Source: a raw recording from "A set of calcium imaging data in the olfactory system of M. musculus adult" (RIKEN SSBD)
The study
In vivo two-photon GCaMP imaging of sensory neuron cell bodies, their axon terminals in olfactory bulb glomeruli, and mitral/tufted (M/T) cells, comparing activity during nasal airflow (natural breathing, artificial sniffing or continuous flow) and during odors at several dilutions.

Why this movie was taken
It is one full-field odor trial from that collection. A living, tracheotomized adult mouse expresses GCaMP3 (brighter when calcium rises) in M/T cells; the view is inferred to be their dendrites in glomeruli. The odor is fenchone, 1:100 (from the file name), with artificial sniffing inferred at one cycle per 0.6 s. Stimulus times are not recorded; onset near 55 s is inferred from sampled trials of the series, and offset is not given. Both panels show the same 509 x 509 µm field. Left: gray fluorescence. Right: dF/F against the 48-53 s mean (black no change; red, yellow, white increasing; blue, cyan decreasing). There are 88 frames, 0.429 s apart, 3-frame running mean, covering 39.9-77.3 s of an 81 s recording. No motion or bleaching correction; single sniffs cannot be resolved, and flicker or banding may be aliasing.

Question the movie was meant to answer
Does M/T cell fluorescence change around the inferred odor time, and if so where, in which direction and for how long?

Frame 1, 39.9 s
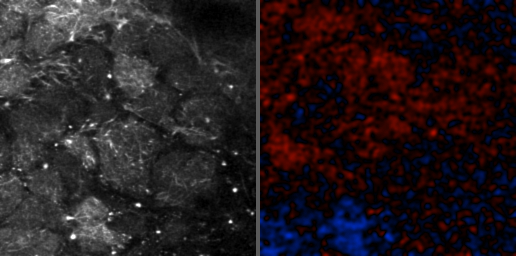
Mitral and tufted (M/T) cells, the output neurons of the olfactory bulb, each typically send one apical dendrite into a single glomerulus. There it branches into a tuft and receives glutamate from sensory axons sharing one odorant receptor. GCaMP3 fills these tufts, so the neuropil appears as rounded, finely fibrous territories. The dark seams between them probably hold unlabelled periglomerular cells, whose inhibition, with that of other interneurons, can pull M/T calcium down. Other work finds that airflow alone, including artificial sniffing, drives sensory axons in about half of glomeruli, with strengths that differ between them (PMC13116878), so some tufts may be active before any odor. Fenchone will test which tufts gain or lose calcium on top of that drive.

About 15 s before the inferred odor onset, the network appears to be at rest or under airflow alone, with no glomerulus strongly active. Many tufts sit slightly above their 48-53 s mean, including two brightly resting glomeruli, about 9% up. A third brightly resting glomerulus lower in the scan, and tissue beside it, sits about 8% below its own. A line scan reaches these glomeruli at different phases of a 0.6 s sniff, so opposite offsets in one frame could be a snapshot of airflow-locked activity and need not be lasting. Resting brightness reflects GCaMP3 expression and dendrite density as well as resting calcium, so the brighter glomeruli need not be the more active ones.

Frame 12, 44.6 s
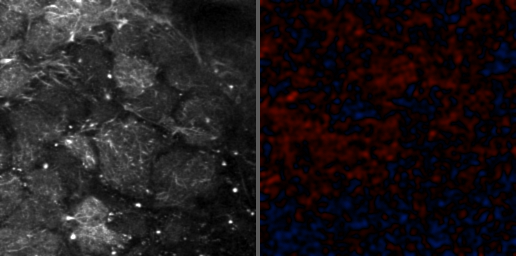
The M/T network remains in its pre-odor state: tuft calcium wanders slightly around baseline, and no glomerulus commits to a sustained rise or fall. The brightly resting glomerulus that began below its reference is already back to it by 40.8 s. A neighbouring group of dimmer tufts dips slightly by 40.8-41.6 s, is raised by about 9% at 42.9 s, and drains away over the next 2-3 s.

The brightly resting glomeruli do something more regular. The round one repeatedly swings by a few percent, high at 41.6, 42.9 and 44.6 s and low between, a cycle of roughly 1.5 s. That is the period at which a 0.6 s sniff would appear when sampled every 0.43 s, so part of this activity is probably airflow-driven firing seen stroboscopically. The slower swing of the dimmer tufts does not fit that rhythm and may be spontaneous M/T bursting shaped by local inhibition. The weak excess still spread over several tufts at 44.6 s is therefore not a response. It shows the size of fluctuation that any fenchone effect must exceed.

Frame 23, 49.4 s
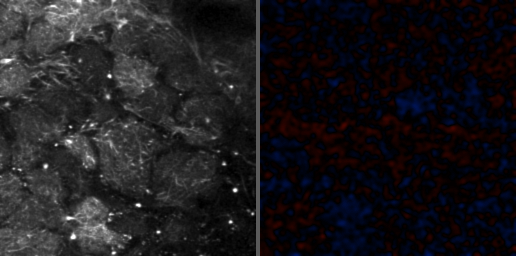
The M/T network is still in its pre-odor state, with no tuft holding a rise or fall. The weak excess spread over several tufts at 44.6 s is gone by 45.5 s, and a similarly faint, broad rise at 47.6 s fades by 48.5 s, so neither is a response.

The small swings follow single glomeruli and keep a steady beat. The brightly resting round tuft dips at 48.5 s and is slightly up by 49.4 s, while another bright glomerulus lower in the scan is slightly low. The roughly 1.5 s cycle is strongest in three brightly resting glomeruli, about 2-3% after smoothing, weaker in the large central one and almost absent from its fibrous neighbour. Its timing slips steadily down the field, as a 0.6 s sniff sampled by a line scan should. Immobile bright puncta do not share the beat, so tissue movement is unlikely. These glomeruli are therefore probably driven by airflow before any odor, in line with the airflow-driven, glomerulus-specific basal activity reported elsewhere (PMC13116878). The quieter map from 48 s is partly expected, because these frames now help define the reference.

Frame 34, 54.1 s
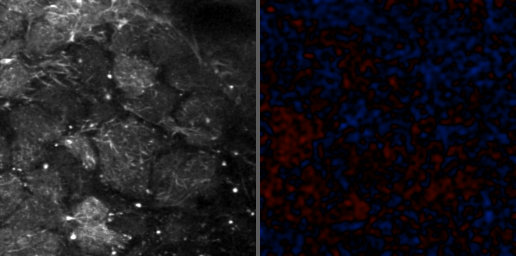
The M/T network stays at its airflow-driven baseline up to about a second before the inferred fenchone onset, with no tuft holding a rise or fall. The dimmer tuft that was low at 49.4 s, together with its brightly resting round neighbour, is weakly raised at 51.9-52.4 s, and the rise is gone by 53.2 s. The other bright glomerulus goes from slightly low to slightly high by 51.1 s, low again at 51.9-52.4 s and high at 52.8 s. In the bright tufts these reversals keep the same roughly 1.5 s beat as before, so they are better read as airflow-locked firing caught at changing sniff phases than as separate bouts of excitation and inhibition.

At 51.9 s the rise spans many tufts on one side of the field while those on the other side dip. The scan reaches them at different sniff phases, so this probably belongs to the same rhythm and is not a spreading signal. The faint excess in one group of tufts at 54.1 s is no larger than these swings, so it is not yet evidence of an odor response.

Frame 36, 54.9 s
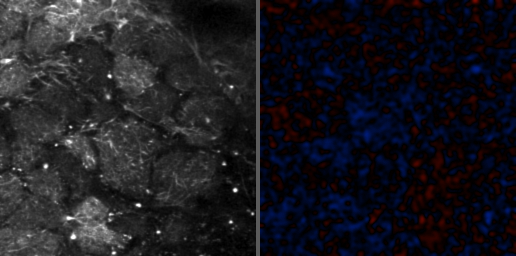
The M/T network reaches the inferred fenchone onset still at baseline, with no tuft showing a clear odor response. The group of tufts that was weakly raised at 54.1 s loses most of that excess within 0.8 s, and the lowest of them dip slightly below their mean, so that rise was another passing fluctuation.

The dim neuropil just above the large central glomerulus behaves a little differently: its calcium is already slightly low at 54.1 s, lowest at 54.5 s and still low at 54.9 s. Less tonic firing under local inhibition could do this, but the dip is small, began before the inferred onset, and looks more lasting than it is because the running mean shares data between neighbouring frames. The fibrous glomerulus beside the large one keeps a faint, patchy excess over the same interval. If fenchone drives either area, its change should now deepen and follow the glomerular border rather than reverse.

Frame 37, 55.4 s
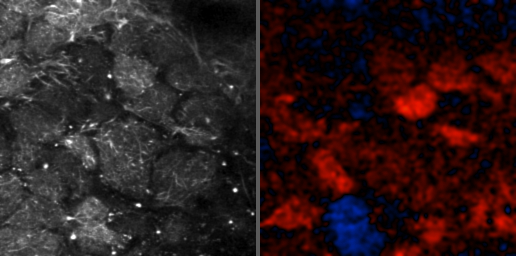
The M/T network now leaves baseline: within one frame, close to the inferred fenchone onset, several glomeruli gain calcium while one loses it. The dim tuft beside the brightly resting round glomerulus rises most, and small tufts flanking the larger glomeruli also rise. The brightly resting tuft near the lower edge falls almost throughout. These changes fill individual glomeruli and exceed the earlier swings, so movement or aliased sniffing is unlikely to explain them.

Sensory axons whose receptors bind fenchone are probably releasing glutamate onto the rising tufts. The falling tuft must have had calcium to lose, suggesting tonic, perhaps airflow-driven, activity that is now curbed by periglomerular or short-axon-cell inhibition, or by reduced sensory input. The near-simultaneous rise and fall cannot be ordered, because the running mean blurs onset. The large central glomerulus rises only faintly, and the dip above it has mostly reversed, so that dip was largely a fluctuation.

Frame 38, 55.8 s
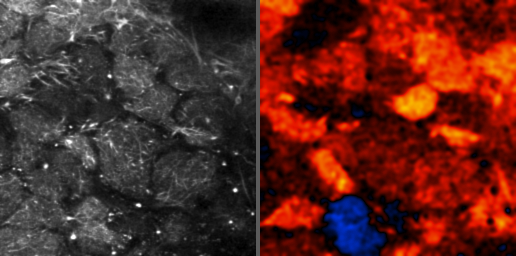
Fenchone's apparent excitation is deepening and spreading through the M/T network, while inhibition stays local. The dim tuft beside the brightly resting round glomerulus still leads. The small flanking tufts strengthen too, and large, dimly resting glomeruli that were barely raised at 55.4 s now gain calcium across their whole width. At 1:100, fenchone probably activates many receptor types, so many glomeruli receive glutamate. Dim tufts may look strongest partly because dF/F divides by a low baseline. Their apparent lateness is not clearly a slower recruitment, since line scanning and the running mean blur the order.

The response remains selective: the glomerulus just beside the leading tuft, the round bright one and the large central one gain little, so shared drive is not simply lifting every tuft equally. The lower bright tuft stays depressed, slightly more deeply, and its border holds against rising neighbours. That fits glomerulus-specific suppression of tonic activity, and argues against a global brightness or focus change.

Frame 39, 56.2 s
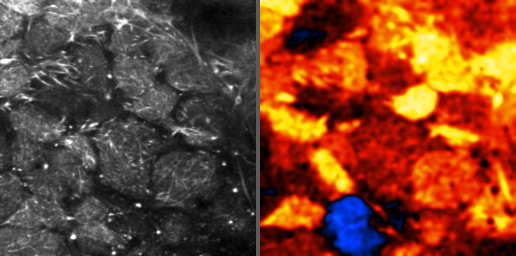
Fenchone's apparent excitation is still building: the tufts that were rising gain much more calcium, while their borders stay put. The large, dimly resting glomeruli now nearly match the leading tuft beside the round bright glomerulus, so its early advantage was mostly one of timing or sensitivity. A small oval body beyond them, possibly a tufted-cell soma, brightens too, suggesting that cells fire as well as receive input. Part of this ramp is the running mean smearing a faster onset, with GCaMP3's own slow rise added.

Selectivity persists. The round bright glomerulus and the large central one gain only weakly, perhaps from slight drive or out-of-focus glow from active neighbours. The central one's fibrous neighbour, in contrast, now gains across its whole territory.

The lower bright tuft falls further, to about 19% below its mean, despite the excitation around it, as expected if inhibition keeps curbing its tonic activity. A second brightly resting glomerulus, near the upper edge, is mixed: one side begins to dip while the rest is still slightly raised, so weak drive and suppression may be competing there. Both showed the pre-odor airflow rhythm, so both had ongoing activity to lose.

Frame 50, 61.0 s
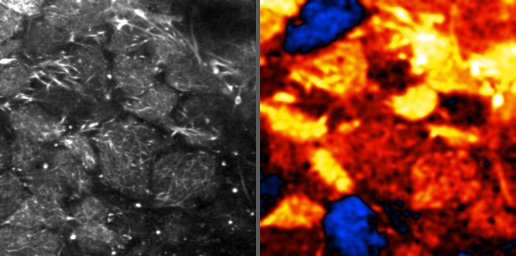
Fenchone's apparent response moves from a shared peak near 57.1 s into glomerulus-specific time courses. The leading tuft and the large, dimly resting glomeruli hold roughly two thirds to four fifths of their calcium gain through 61.0 s, so excitation is probably being renewed by continuing odor input. The oval body brightens further and stays high, which supports its being an active tufted-cell soma.

Other tufts adapt. The fibrous neighbour of the central glomerulus drops by 58.8 s and only partly recovers. The glomerulus beside the leading tuft loses most of a gain that had reached about 30%, with only small patches at or just below baseline by 61.0 s. A thin process and a small tuft near it stay raised until about 59.2 s, then fade. Receptor adaptation, weaker glutamate release or growing inhibition could each do this.

The upper glomerulus's tentative dip is now clear suppression: it fills the territory by 58.0 s and persists. The lower tuft fell sooner and stays low, so the two probably differ in when inhibition outweighs excitation.

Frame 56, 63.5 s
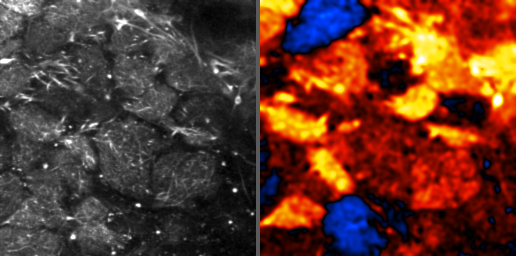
Fenchone's apparent excitation persists about 8 s after onset, but the M/T response is adapting broadly. Between 61.0 and 63.5 s the leading tuft falls from about 100% to 80% above its mean, and the other strongly raised glomeruli and the textured upper one lose a similar fraction. The weak excess in the large central glomerulus shrinks more, and that in the round bright one is almost gone. Receptor adaptation, less glutamate per sniff or growing inhibition could produce such a shared decline.

Cell bodies behave differently. The putative tufted-cell soma keeps most of its calcium. A second small body beside the textured upper glomerulus, which had brightened only slowly, is still climbing and reaches about 100% by 63.5 s. Somatic calcium probably builds up with sustained firing and clears slowly.

A thin process near the field edge and the patch beside it behave differently again: both rise together, peak around 61.8-62.3 s and fade almost to baseline by 63.5 s. The process is probably an M/T dendrite, and their shared timing suggests a brief burst in one cell or in cells with common input; the patch's breadth makes movement alone less likely.

Both suppressed glomeruli stay low without recovering, as sustained inhibition would predict. The glomerulus beside the leading tuft again sits near baseline.

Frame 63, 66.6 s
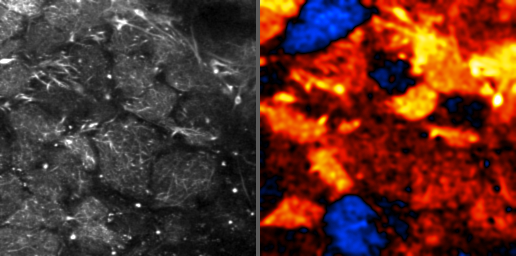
Fenchone's apparent excitation persists about 11 s after onset, but the M/T response is decaying at different rates in different glomeruli. The leading tuft is down to about 70%, roughly half its peak, and loses little more in this interval, whereas the elongated tufts across the field and the textured upper glomerulus lose about a third of what remained. The central glomerulus's fibrous neighbour hardly changes. Such uneven loss fits local adaptation or inhibition better than uniform bleaching, or odor removal with a slow calcium decline. The putative tufted-cell soma stays nearly full.

Airflow still paces the network. During the odor the excited tufts have taken on the 1.5 s beat that betrays the 0.6 s sniff, several times stronger than before odor, while in the two suppressed glomeruli it has shrunk to about half. Each sniff is therefore probably renewing input to the excited tufts, and the suppressed ones have lost part of their airflow-locked activity.

The thin process near the field edge and its adjoining patch rise together again and are still climbing at 66.6 s. This suggests intermittent bursting with shared input rather than one isolated event; the rise is too slow for the sniff beat.

Both suppressed glomeruli remain low. The round bright glomerulus now dips slightly below baseline, perhaps as inhibition outweighs its weak drive, but the change is still small.

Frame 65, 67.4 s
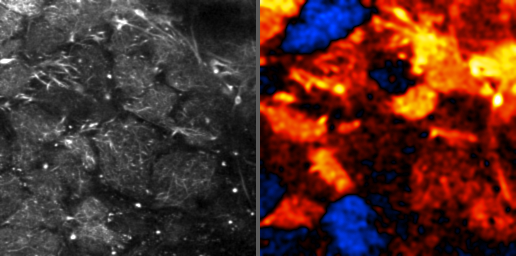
Fenchone's apparent excitation is now confined more tightly to strongly driven M/T tufts, as weaker activity drops out around them. The large central glomerulus loses most of its faint gain between 66.6 and 67.4 s, reaching baseline with small patches just below it. Two tufts near the lower side edge also slip below baseline. Less sniff-locked drive or stronger local inhibition could do this, but the changes are small and slow aliasing of sniffing remains possible.

The central glomerulus's fibrous neighbour keeps a modest gain and stands out more clearly against it. Because the two share scan lines, a uniform band or bleaching alone cannot explain their divergence.

The leading tuft slips a little further and the putative tufted-cell soma barely changes, and both strongly suppressed glomeruli stay low, so odor input probably continues. The thin process and its patch reach the top of their second rise at 67.0-67.4 s, about 5 s after the first peak. A small cell body with a curved process, beside the upper suppressed glomerulus, has meanwhile gained calcium since about 65 s while most tufts declined. The glomerulus beside the leading tuft drifts back to or just above baseline.

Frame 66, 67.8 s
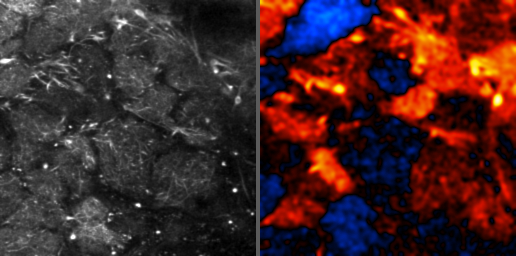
Fenchone's apparent excitation is now weakening across the M/T network in step, rather than one glomerulus at a time. Within 0.4 s the leading tuft drops by about a third, and the putative tufted-cell soma and most other excited tufts also lose part of their gain. These had been declining only slowly for 10 s, so a fall in shared odor input, perhaps odor offset, is now more likely than local adaptation alone. The running mean and GCaMP3's slow decay would soften such a drop, and it is several times larger than the sniff-locked swings.

Inhibition, meanwhile, rebalances unevenly. The lower suppressed glomerulus recovers part of its lost calcium, while the upper one falls further. This opposite behaviour argues against a uniform dimming. The large central glomerulus slips below baseline across much of its territory, and the round bright one stays low more uniformly; lingering inhibition may now outweigh their shrinking drive.

The small cell body with the curved process goes the other way and gains more calcium, as if released from inhibition that the odor had imposed. An offset would need the general decline to continue.

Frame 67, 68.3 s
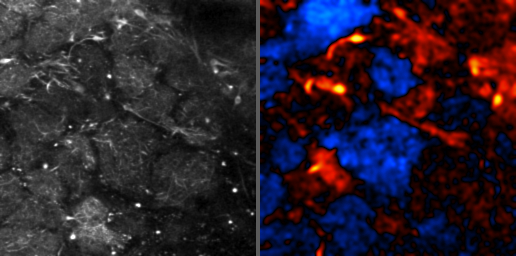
Fenchone's excitation is now collapsing across the M/T network. Most broad excited tufts, including those bordering the round bright glomerulus, lose much of their remaining gain within 0.4 s, and several fall to baseline or just below. The putative tufted-cell soma has also lost about half of its gain since 67.4 s, though it stays well above the tufts around it. The decline has continued rather than reversed, so the odor has probably ended, about 13 s after onset, and glutamate release onto many glomeruli is dropping together.

Suppression follows in tufts that fenchone barely excited: the round bright glomerulus and the large central one fall to about 15% below baseline across their territories. Inhibition that outlasts excitation could cause this undershoot. The lower suppressed glomerulus instead keeps recovering slightly, as if released from odor-driven inhibition, while the upper one stays deeply low.

An offset response appears at the same moment. The small cell body with the curved process beside the upper suppressed glomerulus brightens sharply, and a dim glomerulus next to the lower suppressed tuft rises faintly above a baseline it had kept throughout the odor. Immobile puncta keep their positions to within about 1 µm and their brightness to about 10%, so a focal shift is unlikely. Release from inhibition, or rebound after it, is a plausible cause.

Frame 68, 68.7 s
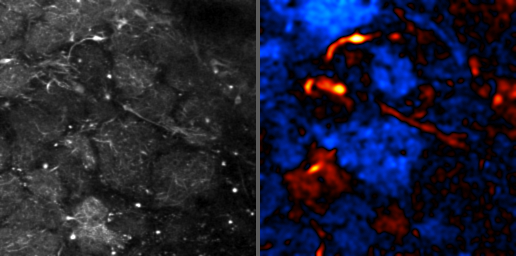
Most of the remaining fenchone excitation has now gone from M/T tufts, as expected if sensory axons have stopped releasing odor-driven glutamate. The broad tufts around the round bright glomerulus drop to patchy baseline or below within 0.4 s, leaving only fragments raised. The putative tufted-cell soma halves again, so it lags the tufts in losing calcium rather than firing on independently. The central glomerulus's fibrous neighbour is back at baseline.

The undershoot spreads while the upper suppressed glomerulus stays deeply low and the round and central ones remain below baseline. The upper fibre bundle, raised during the odor, joins it. Lingering inhibition fits. The lower suppressed tuft has regained more than half of its loss.

Against this fall, a few elements are excited by odor offset. The small cell body with the curved process climbs to well over 100%. A moderately bright glomerulus on the far side of the elongated tuft beside the central glomerulus, only slightly raised during the odor, now gains calcium, and the dim glomerulus next to the lower suppressed tuft stays up. All three repeat in two other trials of the series. Offset-excited cells and glomeruli are known in this layer but are a small minority, about 2-3% of responders (PMC3578271). The diagonal dendrite only keeps a small, falling residue.

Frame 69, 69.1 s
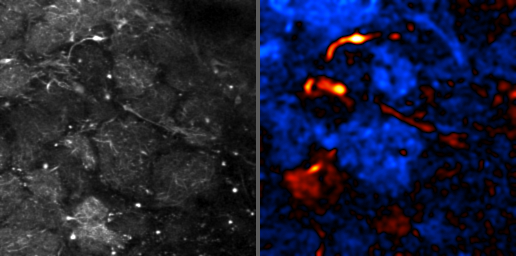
The last fenchone-driven calcium is now clearing from the M/T cells near the side edge, while the rest of the network settles into a shallow undershoot. The putative tufted-cell soma loses most of its remaining gain and the tissue around it breaks into weak fragments. A compact structure nearby, probably a dendrite or small soma, falls from clearly raised to baseline. This late clearance supports slower calcium decay there after odor input stopped, although the running mean stretches it.

Elsewhere the fast phase is over. The round bright and central glomeruli hold about the same deficit, and faint undershoot now reaches tissue that was still patchily raised. The upper suppressed glomerulus is still low but has begun to recover, about a second and a half later than the lower one, so its suppression outlasts the apparent odor end only briefly.

The offset-excited elements peak. The cell with the curved process gains a little more, and the glomerulus on the far side of the elongated tuft reaches about 18% above baseline, its highest value in the trial so far. The upper fibre bundle remains low. Calcium rising here while it falls elsewhere fits offset excitation, since a general slow clearance could not produce it.

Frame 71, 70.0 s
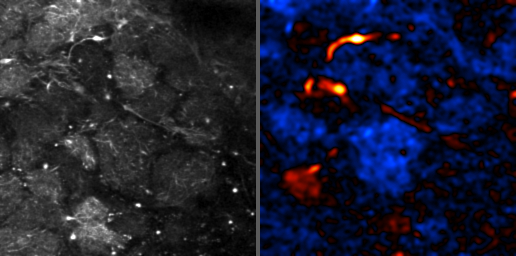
The M/T undershoot now starts to resolve, glomerulus by glomerulus. The upper suppressed glomerulus, about 20% low at 69.1 s, is nearly back to baseline by 70.0 s, some 2 s after the apparent odor end. The round bright glomerulus recovers progressively over the same second and is only about half as low. The large central glomerulus, by contrast, stays about 16% low across its territory. Local inhibition may be lifting sooner in some glomeruli; this uneven recovery is harder to explain by uniform bleaching, though slow aliasing of sniffing could contribute.

The offset-excited glomerulus keeps its gain at first and then begins to fade, while the last residue clears from the elongated tuft between it and the central one, so only a compact raised territory remains. Calcium there is probably clearing after a brief offset burst, rather than being renewed by odor input.

The cell with the curved process stays at its peak, and the small cell body below it, which filled slowly during the odor, is almost unchanged. Two cell bodies therefore hold calcium long after most tufts have lost it, the first switched on at offset and the second still carrying its odor response. The upper fibre bundle drifts back toward baseline.

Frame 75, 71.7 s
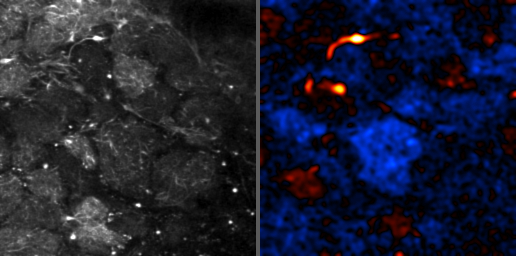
The M/T network is still settling after fenchone: residual calcium keeps clearing while the undershoot lifts in some glomeruli and holds or deepens in others. The offset-excited glomerulus near the elongated tuft fades from about 15% to under 10% between 70.0 and 71.7 s, as expected of slow clearance without renewed input. The large central glomerulus recovers nothing, its deficit filling the territory right to its border. The round bright one is nearly at baseline, and tissue near the upper edge turns faintly positive by 71.7 s. The leading tuft, the most strongly excited early on, sinks instead to about 13% below baseline. Inhibition that outlasts the odor, or reduced input from sensory axons after their strong drive, could keep such tufts low.

The diagonal dendrite and the patch at its far end lose their remaining gain together, so that signal was probably decaying odor-evoked calcium. The cell body with the curved process barely dims, although its arms begin to fade, so its calcium is unusually persistent. A weak new patch in a dim glomerulus toward the side edge is no larger than pre-odor swings.

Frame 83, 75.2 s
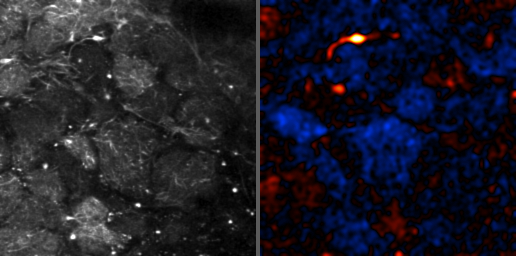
The large central glomerulus, which had not recovered by 71.7 s, now slowly regains calcium. Its deficit stays near 15% until about 73 s, then shrinks in steps to about 8% and is faint and ragged by 75.2 s, so its post-fenchone suppression is reversible, probably as local inhibition wanes. Two neighbours that fenchone had strongly excited, the leading tuft and the broad tuft on the other side, do not follow: both stay about 10-14% below baseline. Their shared history of strong drive suggests an after-effect of excitation, such as adaptation of their input or recruited inhibition. The central glomerulus shares scan lines with part of these low tufts, so uniform bleaching or a scan band cannot explain both courses.

The small cell body below the curved process loses about half of its remaining calcium, the slow end of its odor response. The cell with the curved process still barely dims in its body, although its arms lose more. Calcium this persistent several seconds after the apparent odor end means either continued firing or very slow clearance; the soma and arms differ as expected of a large and a thin compartment. The dim offset-excited glomerulus near the lower suppressed tuft also stays slightly raised.

The weak patch in the dim glomerulus toward the side edge shrinks by 73.9 s and returns at 74.7 s, fitting ongoing baseline fluctuation rather than a new odor response.

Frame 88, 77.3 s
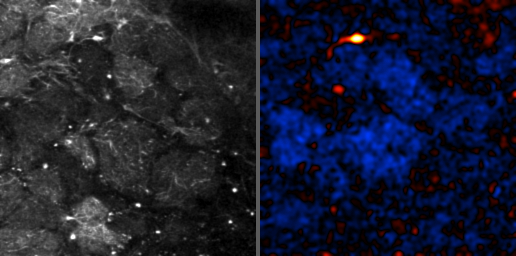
The M/T network ends the movie with a shallow calcium deficit rather than a clean return to its pre-odor baseline. The large central glomerulus is low across its territory again from about 76 s and slightly lower by 77.3 s, so its recovery was incomplete and at least partly a fluctuation. The low area beside it spreads into adjoining neuropil, while weak excess toward the side edge shrinks. The round bright glomerulus slips well below baseline only in the last step. That frame is noisier, as if averaged over fewer scans, and this glomerulus carries a strong sniff-locked beat, so the step is probably a sniff phase and not an event.

The airflow beat itself is back near its pre-odor strength in the round bright and both suppressed glomeruli, so their airflow drive has not been lost. It stays weaker than before in the leading tuft, which remains about 10% low. The central glomerulus's fibrous neighbour ends almost at baseline, which argues against uniform bleaching as the whole explanation; lasting inhibition or reduced input to the strongly driven tufts remains possible.

The small cell body below the curved process keeps fading, as expected of slow calcium clearance. The curved cell's arms approach baseline while its body stays bright, so that offset response outlasts the movie. No tuft shows renewed excitation; the broad fenchone response has ended.

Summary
M/T cells collect glutamate from receptor-specific sensory axons through tufts in glomeruli, where local interneurons can curb them. GCaMP3 reports the resulting calcium balance. From 39.9 to 54.9 s, tufts only fluctuated around baseline, and in some brightly resting glomeruli the fluctuation kept the aliased beat of the 0.6 s sniff, so they were probably airflow-driven. At 55.4 s, several glomeruli gained calcium while one brightly resting, airflow-driven glomerulus lost it. Excitation peaked near 57.1 s, and suppression filled a second such glomerulus by 58.0 s. Most excited tufts then adapted gradually, the leading one to about half its peak by 66.6 s, while a putative tufted-cell soma stayed nearly full.

Excitation collapsed between 67.8 and 69.1 s, suggesting odor offset. The lower suppressed glomerulus began to recover at once; the upper one was low until 68.7 s and near baseline by 70.0 s. The round bright and large central glomeruli fell below baseline around offset. A small cell body with a curved process and two glomeruli instead gained calcium at offset. The round glomerulus had nearly recovered by 71.7 s, but the central glomerulus and several strongly excited tufts ended about 10% low.

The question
Largely yes. M/T fluorescence clearly changes near the inferred onset: the quiet map through 54.9 s gives way at 55.4 s to changes that fill individual glomeruli. Many rise and at least two fall by about 20%, one near the lower edge from 55.4 s and one near the upper edge by 58.0 s; 66.6 s shows both signs together. The main rise lasts about 12-13 s, and 68.7 s shows its collapse. Two further fenchone trials of the series show the same glomeruli, signs and offset responses, so the pattern is reproducible and locked to the trial. Without recorded stimulus times or blank trials, neither fenchone as the cause nor the offset is proven. Smoothing prevents exact latencies, and the cause of the final shallow deficit is open.

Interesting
1. The two suppressed glomeruli differ in timing: the lower falls first and starts to recover first, by roughly 1-2 s each way. Both carry a strong sniff-locked beat before odor that weakens during it, while the excited tufts gain one. Fenchone may therefore remove airflow-driven activity, by inhibition or at the sensory axons. I am confident of the difference, not the cause. Imaging sensory terminals and M/T tufts together, with airflow on and off and local GABA receptor block, would separate these.

2. A small cell body with a curved process, modestly raised during the odor, brightens sharply as the odor response collapses and is still bright at 77.3 s; two glomeruli rise faintly with it. The same happens in both other trials, while immobile puncta hold position and brightness, so I am fairly confident it is an offset response and not displacement. Offset-excited cells are about 3% of responders around glomeruli in other work (PMC3578271). The cell type and mechanism are unknown; varying odor duration with a calcium-insensitive red marker would test both.

3. The round bright and central glomeruli, weakly excited early, fall below baseline around offset in all three trials. The round one's sniff beat persists afterward, so its airflow drive has not simply stopped; odor may recruit inhibition that outlasts excitation. I am confident of the undershoot but unsure of its mechanism. Varying odor duration and concentration, with blank trials and inhibitory-neuron silencing, would test this.

